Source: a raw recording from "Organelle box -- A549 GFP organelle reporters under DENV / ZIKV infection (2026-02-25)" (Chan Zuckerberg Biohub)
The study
Live A549 human lung adenocarcinoma cells, each well carrying one GFP-tagged organelle marker, were imaged in 3D on a spinning-disk confocal every 6 h under four conditions: two uninfected replicate wells, dengue virus and Zika virus.

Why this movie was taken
It is one field of a systematic collection made to follow organelle markers and cell appearance during infection; it was not chosen for what it shows and may be uneventful. This is dengue well C4 (9 fields with this marker; fields may overlap and are not independent replicates). Left: GFP-tagged ATP1B3, a plasma membrane marker, as a maximum projection that may not span the whole cell depth, gamma 0.7, fixed contrast, brightest parts may saturate. Right: label-free phase, one plane, reconstructed from brightfield. 0.352 µm per pixel. Four frames, at 0, 6, 12 and 18 h after the first; filming began a few hours after virus was added, dose not given. No channel reports which cells are infected. Cells can move, divide or detach unseen between frames. No correction for bleaching, drift or focus.

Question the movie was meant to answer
Do the distribution and brightness of ATP1B3-GFP, and the shape, number and arrangement of the cells, change over 18 h in a dengue-exposed well, and if so, how?

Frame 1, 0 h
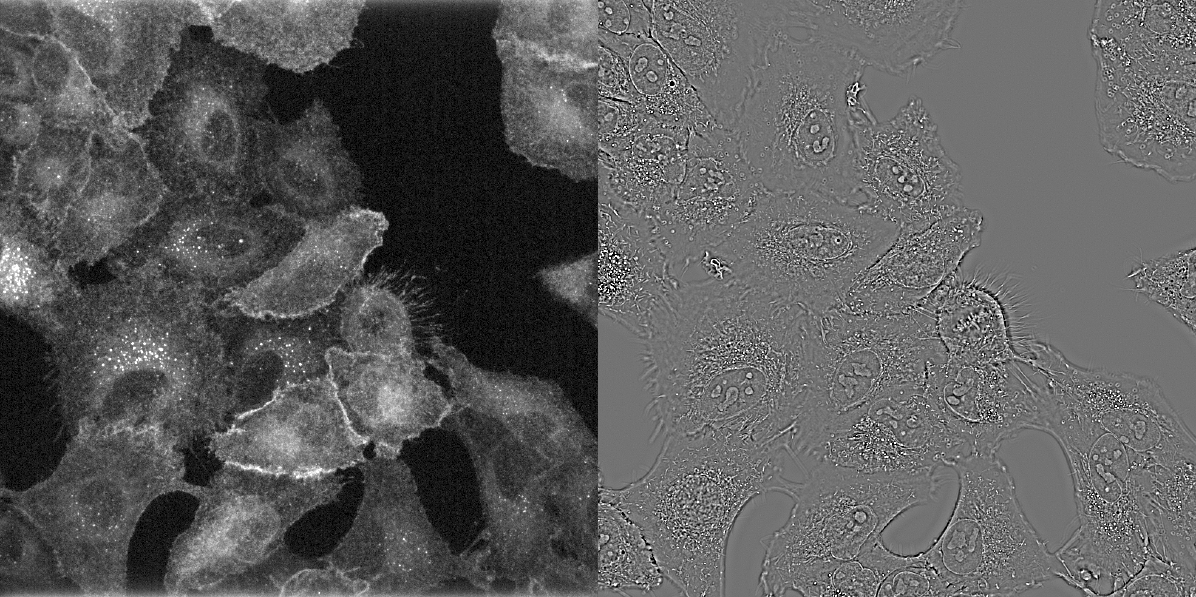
These A549 cells are lung-derived epithelial cells carrying GFP on ATP1B3, the β3 subunit of the Na⁺/K⁺-ATPase. The β subunit pairs with the catalytic α subunit in the ER and helps it reach the plasma membrane (PMC8192048), where the pump exports sodium and imports potassium. Dengue is known to enter by endocytosis and replicate on remodelled ER, so infection could alter delivery or recycling of this protein, or cell adhesion and survival.

At this point, a few hours after virus addition, the cells form a loose, well-spread sheet with open gaps, and phase shows intact nuclei with clear nucleoli in most of them. ATP1B3 covers the cell surfaces and is strongest along some margins and contacts, where membrane probably folds or overlaps in projection. Some cells also hold bright puncta beside the nucleus, probably endosomes or lysosomes, while neighbours have few; this, like the uneven overall brightness, could reflect differences in expression or turnover and cannot identify infection.

One compact cell at the sheet's free edge is dividing. It has no nuclear outline, and a comb-like bar of condensed chromosomes lies across its middle, where ATP1B3 membranes are sparse, as expected at metaphase. The fringe of ATP1B3-bearing fibres around it is therefore best read as retraction fibres, left holding the substrate as the cell rounded up. Cells are thus still cycling, and nothing here yet indicates widespread virus-induced damage.

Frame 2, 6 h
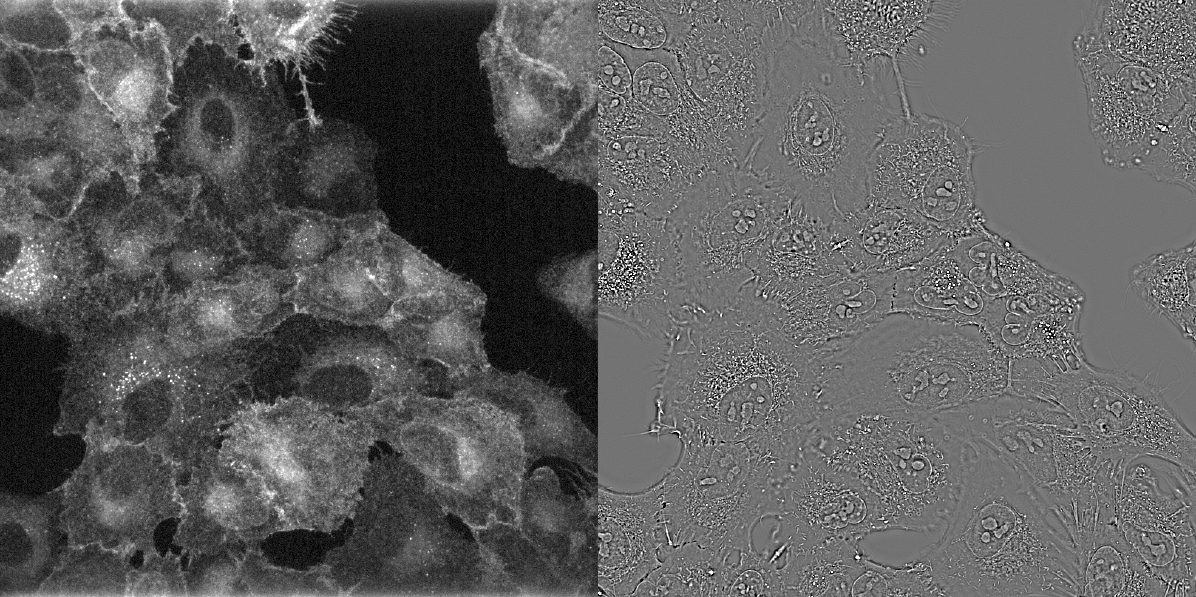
The sheet is remodelling actively: cells have spread, moved and traded neighbours, narrowing several gaps and carrying the free edge outward past where the metaphase cell sat. That cell's fringe is gone, and several small cells now occupy the edge, three of them with deeply lobed nuclei folded around a granular centre. Two could be its daughters after an unseen division, but migration could also have brought cells there. The lobing is not a sign of dengue by itself, because some uninfected A549 cells in this collection have similar nuclei.

Another edge cell, at the top, has drawn in its margin, leaving ATP1B3-bearing fibres and a thick membrane tether to its neighbour. It is probably entering or in mitosis: phase shows coarse bars resembling condensed chromosomes rather than a smooth nucleus, over an oval that ATP1B3 membranes avoid, though the cell is cut by the field edge. Its brighter signal probably reflects membrane gathered into a thicker body.

The sharp ATP1B3 margins of the central cells have given way to ragged, lamella-like borders, as expected when contacts turn over. Several cells show a diffuse glow beside the nucleus, either secretory-pathway protein or simply cell thickness, while puncta persist in some. Overall ATP1B3 brightness is unchanged, and most nuclei remain intact, so no widespread cytopathic effect is evident.

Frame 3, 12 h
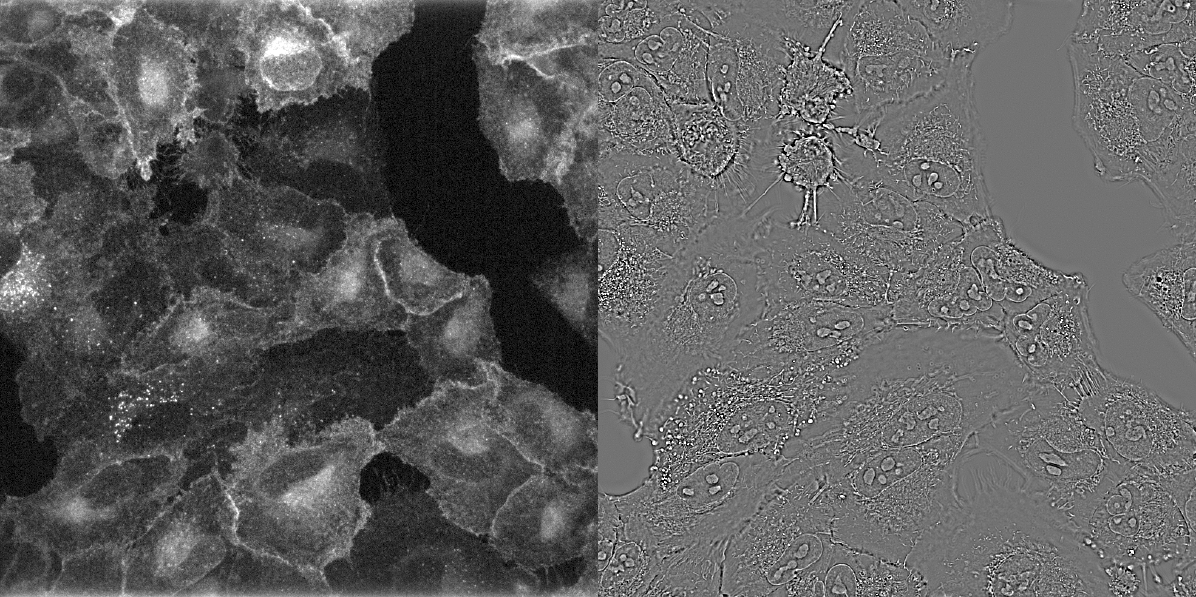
The sheet is still dividing and closing up. Where a large, flat, weakly labelled cell lay below the top edge cell, there are now two compact cells of similar size, side by side. Both are about as dim in ATP1B3 as that cell and are anchored by fibres, with substrate exposed around them. Daughters respreading after mitosis fit best, though their rough, blebbed surfaces leave contraction or early death possible. Just beside them a third cell has rounded onto short retraction fibres; it has no nuclear outline and holds clumps resembling condensed chromosomes where ATP1B3 is sparse, so it is probably in mitosis.

The rounded top edge cell and its tether are gone. Two spread cells now lie there with a bright ATP1B3 contact between them, plausibly its daughters, which argues against detachment. In one of them ATP1B3 outlines the nucleus and fills a bright cap beside it, probably nuclear envelope and ER plus Golgi-region membrane. Uninfected cells in other wells show the same ring and cap, so it need not mean viral retention.

Lower down, several contacts have regained sharp ATP1B3 margins. Central cells look dimmer, but the median signal is only about 13% below the start, close to the fall of 6–11% in uninfected fields, so thinning or bleaching could explain it. One puncta-rich cell has filled with coarse, rounded vesicles in phase, suggesting vesicle accumulation or stress. Most nuclei still look intact, so a dengue effect remains unproven.

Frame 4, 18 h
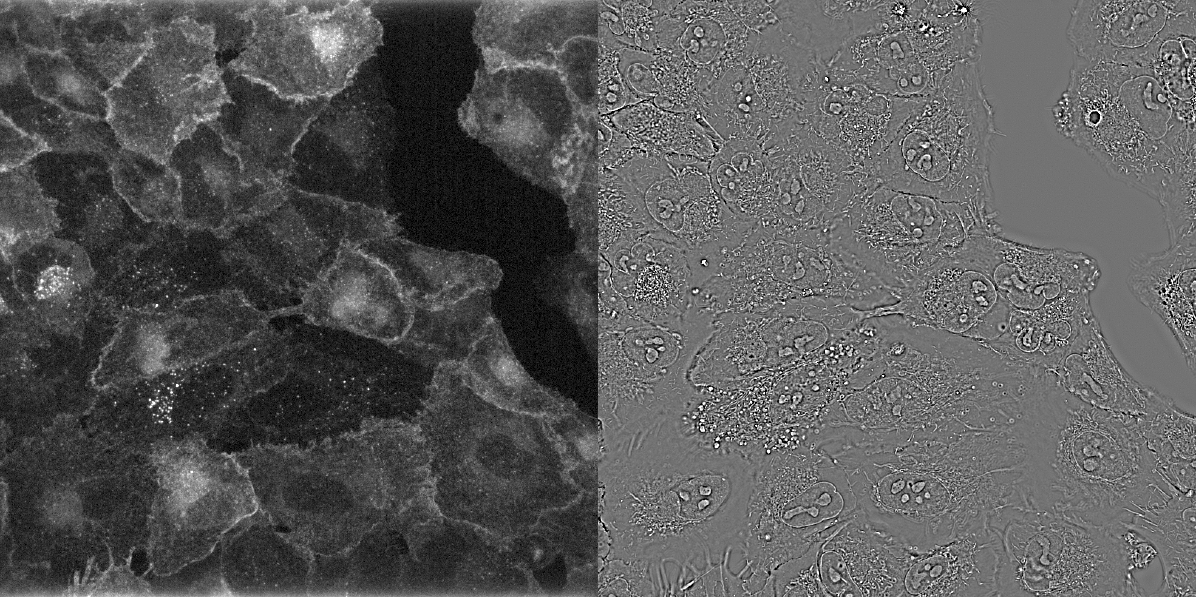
ATP1B3 has dimmed across the whole sheet in these last 6 h. The median signal over cells has fallen by more than a quarter since 12 h, in every part of the field, and now stands about 37% below the start. Two other fields of this dengue well also end dim, at about 69% and 47% of their start, whereas three uninfected fields end at 88–90%, so bleaching alone is an unlikely cause. Less synthesis would fit, because dengue represses host translation in A549 cells (PMC5225315), and ATP1B3 was halved in a nuclear fraction of dengue-2-infected A549 cells at 28 h (PMC3966871). With one dengue well and no infection marker, a difference in focus depth or in the well remains possible.

The sheet has nevertheless closed up rather than broken down. Cells have spread over the exposed substrate beside the two compact cells, the gap at the left and the smaller gap lower down, while the large gap at the right remains open. Two flat, dim cells with intact nuclei lie near where the compact pair stood, which strengthens the case for daughters respreading after mitosis, although replacement by neighbours in the unseen 6 h is possible. The rounded cell beside them has also gone, and spread cells occupy its place.

ATP1B3, though weaker, still outlines many contacts, especially among the upper-left cells, so the pump subunit remains at the surface. The perinuclear ring at the top edge is gone, and a one-sided glow marks a cell there, probably secretory-pathway membrane or local thickness.

The vesicle-filled cell persists, packed with coarse vesicles in phase, only some apparently carrying ATP1B3. Another cell now gathers its puncta tightly beside its nucleus, suggesting clustered endosomes or lysosomes; such puncta were present from the start. No widespread rounding or cell loss is visible.

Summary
A549 cells keep ATP1B3, the Na⁺/K⁺-ATPase β3 subunit, at their surface through secretory delivery and recycling, while they continually divide, remake contacts and migrate. At 0 h the cells formed a loose sheet with ATP1B3 along several margins, puncta, probably endosomes or lysosomes, in a few cells, and one metaphase cell on retraction fibres at the free edge. By 6 h that edge had advanced and held small cells with lobed nuclei, several sharp margins had become ragged, and a top edge cell had rounded onto fibres and a tether, probably in mitosis. By 12 h two spread cells lay there, two compact cells, probably daughters, lay where a flat cell had been, and a third cell had rounded, probably in mitosis. One puncta-rich cell had filled with coarse vesicles. By 18 h flat cells covered the pair's former position, the left and lower gaps had closed, and the right-hand gap had narrowed from about 7,500 to 4,200 µm² within the field. ATP1B3 still outlined many contacts but had dimmed throughout the sheet, mostly between 12 and 18 h. The sheet filled in rather than deteriorating while its ATP1B3 signal fell.

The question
Partly answered. ATP1B3 brightness did change: the median signal over cells was 99%, 87% and 63% of the start at 6, 12 and 18 h. Two other fields of the same dengue well ended at 69% and 47%, and three fields from two uninfected wells at 88–90%. The late fall is therefore specific to the dengue well in this comparison and is not explained by bleaching alone. Its distribution changed mainly in individual cells: margins softened in the centre at 6 h and sharpened elsewhere at 12 and 18 h, and a top edge cell showed a perinuclear ring at 12 h that uninfected cells also show. Cells moved, divided, respread and became more closely packed; cells covered about 78% of the field at 0 h and 91% at 18 h, and nuclei rose from about 30 to about 40 by eye, from division, immigration or both. No widespread rounding or loss appears. Uninfected fields fill in similarly. Dengue is a plausible cause of the dimming but is not shown, because infected cells are unmarked and all dengue fields come from one well.

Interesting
1. ATP1B3 dimmed across the sheet after 12 h while contacts and spreading persisted. Dengue represses host translation in A549 cells (PMC5225315), and ATP1B3 was halved in a nuclear fraction of dengue-2-infected A549 cells at 28 h (PMC3966871), so reduced synthesis is a reasonable guess; faster turnover, cell thinning or a focus difference could contribute. The fall is well supported, its cause is not. Replicate wells with NS3 immunostaining in the same cells, plus surface labelling of ATP1B3, would test it.

2. One puncta-rich cell filled with coarse vesicles by 12 and 18 h, while its surface ATP1B3 looked weak. Vesicle build-up is fairly certain; lysosomal stress, lipid droplets or infection are all possible causes. LAMP1 and neutral-lipid staining, with dengue NS3 or envelope immunostaining, would separate them.

3. The compact pair at 12 h was about as dim in ATP1B3 as the flat cell before it, and dim flat cells lay nearby at 18 h. If they are its daughters, expression level may be inherited across division and explain the patchy sheet. Confidence is moderate, since the 6 h gaps break lineage. Imaging every 10 minutes with a nuclear marker would test this.

